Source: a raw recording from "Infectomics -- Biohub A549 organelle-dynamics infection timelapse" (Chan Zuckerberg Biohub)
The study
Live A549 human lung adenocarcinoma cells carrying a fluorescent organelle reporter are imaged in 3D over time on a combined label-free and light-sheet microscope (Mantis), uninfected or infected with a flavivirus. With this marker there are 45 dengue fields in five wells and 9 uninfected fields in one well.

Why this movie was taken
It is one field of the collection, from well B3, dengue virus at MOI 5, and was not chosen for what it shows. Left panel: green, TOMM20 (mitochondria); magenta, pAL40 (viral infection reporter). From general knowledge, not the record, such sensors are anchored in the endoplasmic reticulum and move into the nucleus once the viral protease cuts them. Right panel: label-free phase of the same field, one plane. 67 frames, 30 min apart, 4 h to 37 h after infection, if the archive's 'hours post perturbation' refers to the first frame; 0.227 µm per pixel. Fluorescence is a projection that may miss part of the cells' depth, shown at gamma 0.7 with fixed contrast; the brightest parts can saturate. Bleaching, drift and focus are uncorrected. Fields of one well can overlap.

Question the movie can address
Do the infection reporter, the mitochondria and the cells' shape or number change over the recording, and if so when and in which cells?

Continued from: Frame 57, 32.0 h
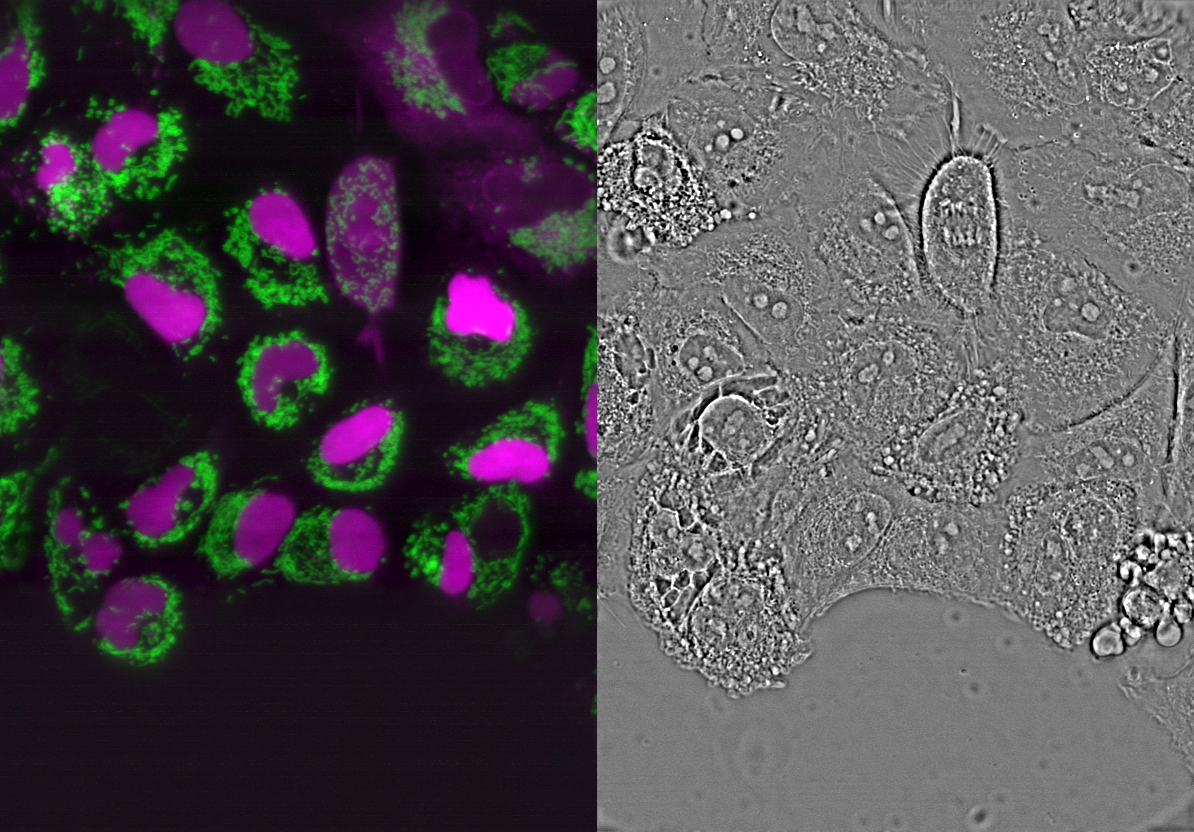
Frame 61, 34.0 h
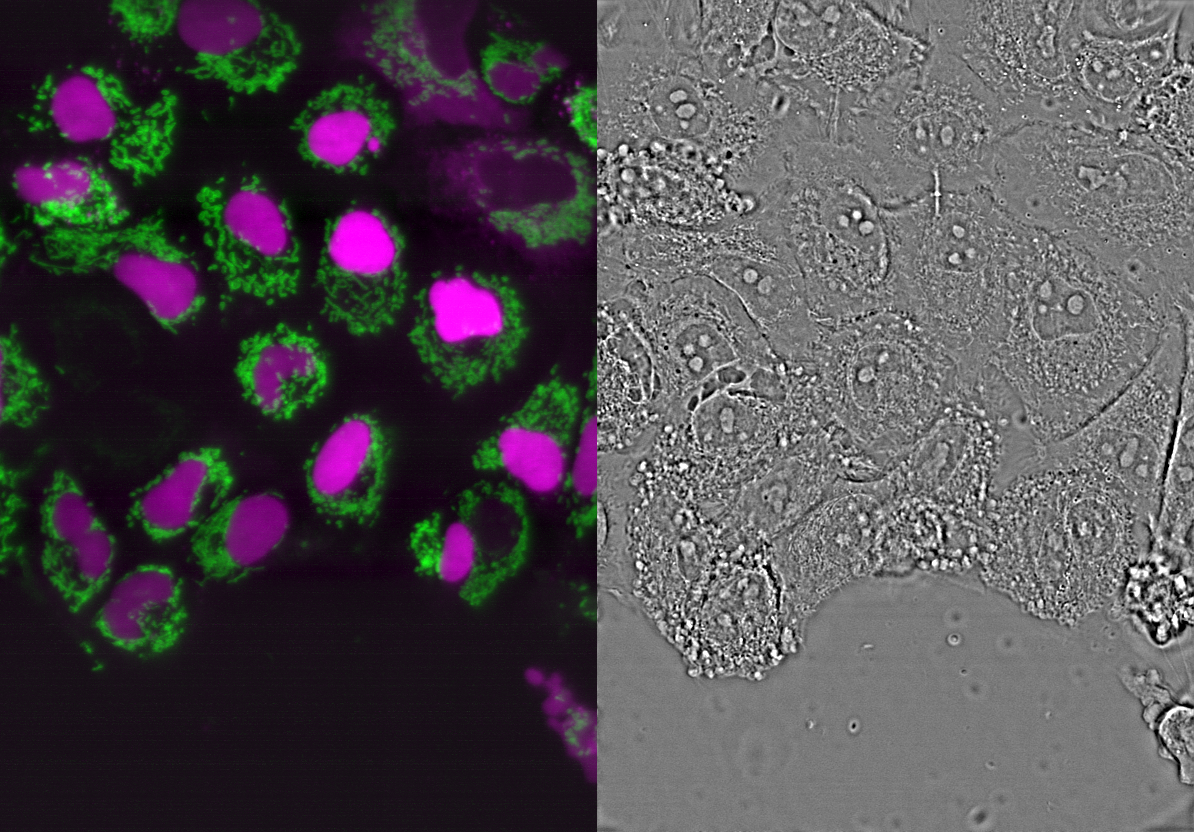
The strong expresser completes division. By 32.5 h its two daughters are already flat with nuclei near the display limit, again too fast to need new cleavage, so heavy protease activity blocked neither anaphase nor re-import. A cross-shaped thread between them, probably the midbody, persists to 34.0 h, so final abscission may be pending. The upper daughter's nucleus carries a small reporter-filled satellite from 33.0 h, probably a micronucleus or bud from a mis-segregated chromosome; that also occurs in uninfected cancer cells.

Death now looks likelier at the free edge. The right cell of the pair lining the bare notch has normal-looking nuclear reporter and mitochondria at 32.5 h, then loses both by 33.0 h while its border turns refractile, leaving a granular remnant. Membrane rupture or detachment would explain this. The blebbed right-end cell condenses and loses its signals instead of dividing, supporting death. A cell farther right rounds up on retraction fibres, with reporter-filled blebs, either mitotic or dying.

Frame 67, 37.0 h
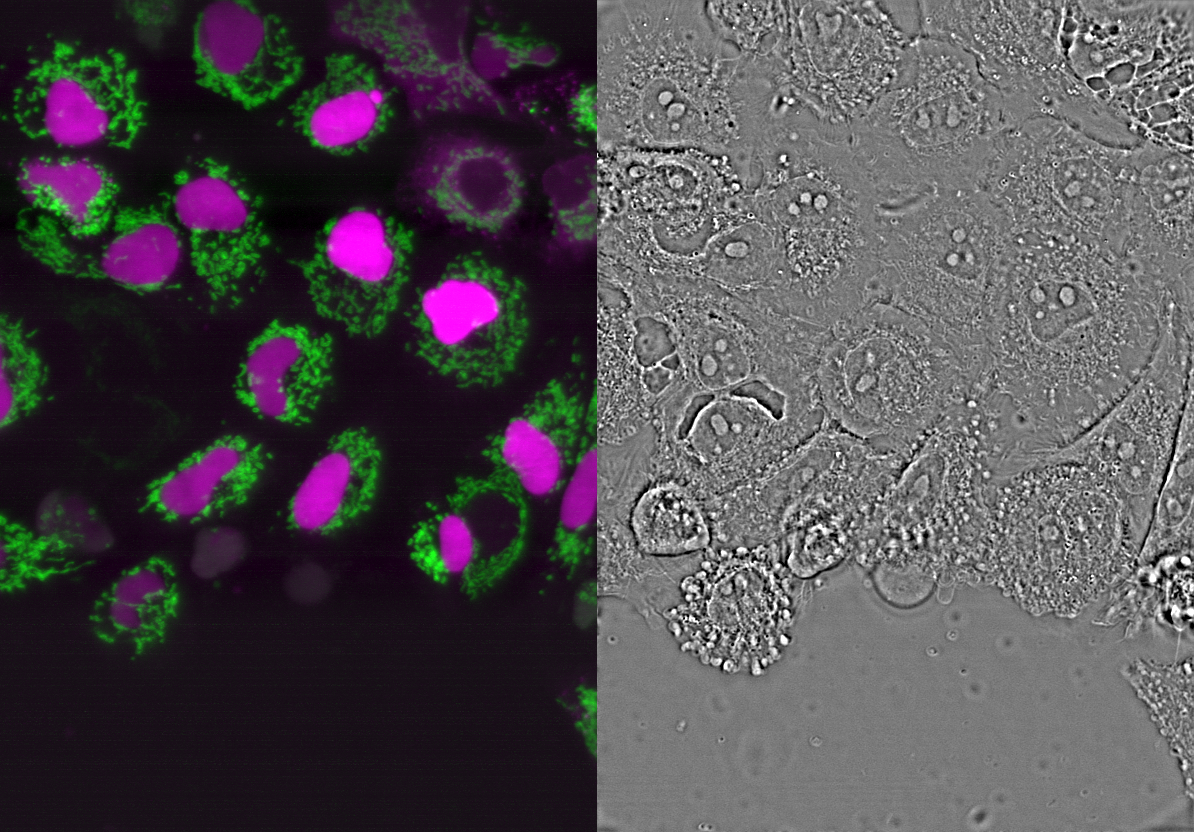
The lower uncut expresser divides, which tests how the sensor behaves without cleavage. Still flat at 35.0 h, at 35.5 h it is pulled up on long retraction fibres with scattered mitochondria; by 36.0 h it is two daughters, and by 36.5 h both have round nuclei ringed by mitochondria. Their nuclei stay about as dim as before and darker than the brightest surrounding reporter, unlike the cleaved expresser's daughters, so nuclear refilling depends on cut sensor rather than on mitosis.

Death now concentrates at the free edge. Two more nuclear-positive cells there shrink and lose their mitochondrial signal and then most of their reporter: the one beside the notch between 35.5 and 36.0 h, the one at the patch's lower left between 36.0 and 37.0 h. Both end as compact, refractile bodies, fitting apoptosis. The remnant of the cell lost at 33.0 h swells into a smooth balloon with faint reporter, probably secondary necrosis. The neighbouring granular cell contracts, blebs heavily and keeps sparse mitochondria, so it may follow. Infection probably contributes, but sparse contacts or light stress remain possible.

The rounded cell farther right was not dying: it flattens by 34.5 to 35.0 h with mitochondria present, probably after mitosis. The cleaved expresser's daughters lose their connecting thread by 35.0 h, so abscission is probably complete; the micronucleus-like satellite persists. Brightly positive interior cells keep their mitochondrial networks, so by 37 h sensor cleavage alone does not predict death.

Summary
Dengue translates its genome on the ER, and its protease probably frees the ER-anchored reporter to enter the nucleus. At 4 h the sensor lies mainly around nuclei and in cytoplasmic puncta. From about 6 to 8 h it accumulates in nuclei of weak expressers such as the arm and right-margin cells, then in the notch, central and most other weak or moderate expressers by 10.5 to 12 h. Two strong expressers follow at 14 to 18 h, losing cytoplasmic signal as their nuclei brighten, the clearest evidence of cleavage. Infected-looking cells keep cycling: reporter spills out during mitosis and refills daughter nuclei within about an hour, even in a very bright cell dividing at 31.5 to 32.5 h. An uncut strong expresser dividing at 35.5 to 36 h leaves its daughters' nuclei dim. Mitochondria scatter as short pieces in mitosis, then regroup around nuclei. They also shift, form rings and loosen without general collapse. Some cells vacuolate from about 28 h, at least one reversibly. One cell at the left margin probably dies at 22 h, and from 32 h several free-edge cells bleb or shrink and lose mitochondrial and reporter signal, while most interior positive cells stay spread.

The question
Largely for the reporter, partly for the rest. The reporter clearly changes: compare 4.0 h with 10.5 and 18.0 h. Onset differs between cells, and two strong expressers still show mainly uncut sensor at 35 h. In two uninfected fields from one well, the sensor stays out of nuclei to 37 h, even after division, so the nuclear shift is best explained by infection. Mitochondria rearrange repeatedly; TOMM20 dims to about half, but to a half or two thirds in the uninfected fields too, so bleaching explains most of it and lasting loss is not shown. Shape changes with mitosis (10.5 h), vacuolation (28 to 31 h) and edge-cell shrinkage (32 to 37.0 h). Foamy vacuolation was not seen in the uninfected frames compared, but appears in another infected well; attributing the deaths to dengue remains provisional. Divisions add cells and deaths remove some, but migration across the field prevents a reliable net count.

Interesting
1. Reporter-positive cells complete mitosis, so presumed protease activity need not arrest the cycle. Division is certain; infection is supported by the uninfected fields but not stained. Staining daughters for NS3 or double-stranded RNA would test whether both inherit replication; a cleavage-resistant sensor would confirm that only cut sensor refills nuclei.

2. A strong expresser keeps a dim, rimmed nucleus among positive cells, then divides at 35.5 to 36 h into two daughters with dim nuclei. It may be uninfected, restricting replication, or slow to cleave abundant substrate. The contrast is clear, its cause unknown. End-point viral RNA staining, plus interferon-response readouts and JAK inhibition, could separate these.

3. Late death clusters at the free edge while the brightest interior cells survive, so sensor cleavage alone does not predict death. Sparse contacts, tension or viral load may matter. Confidence is moderate, given few deaths in one field. Caspase and membrane-integrity dyes at matched infected and uninfected edges and interiors, with light-dose controls, would test this.

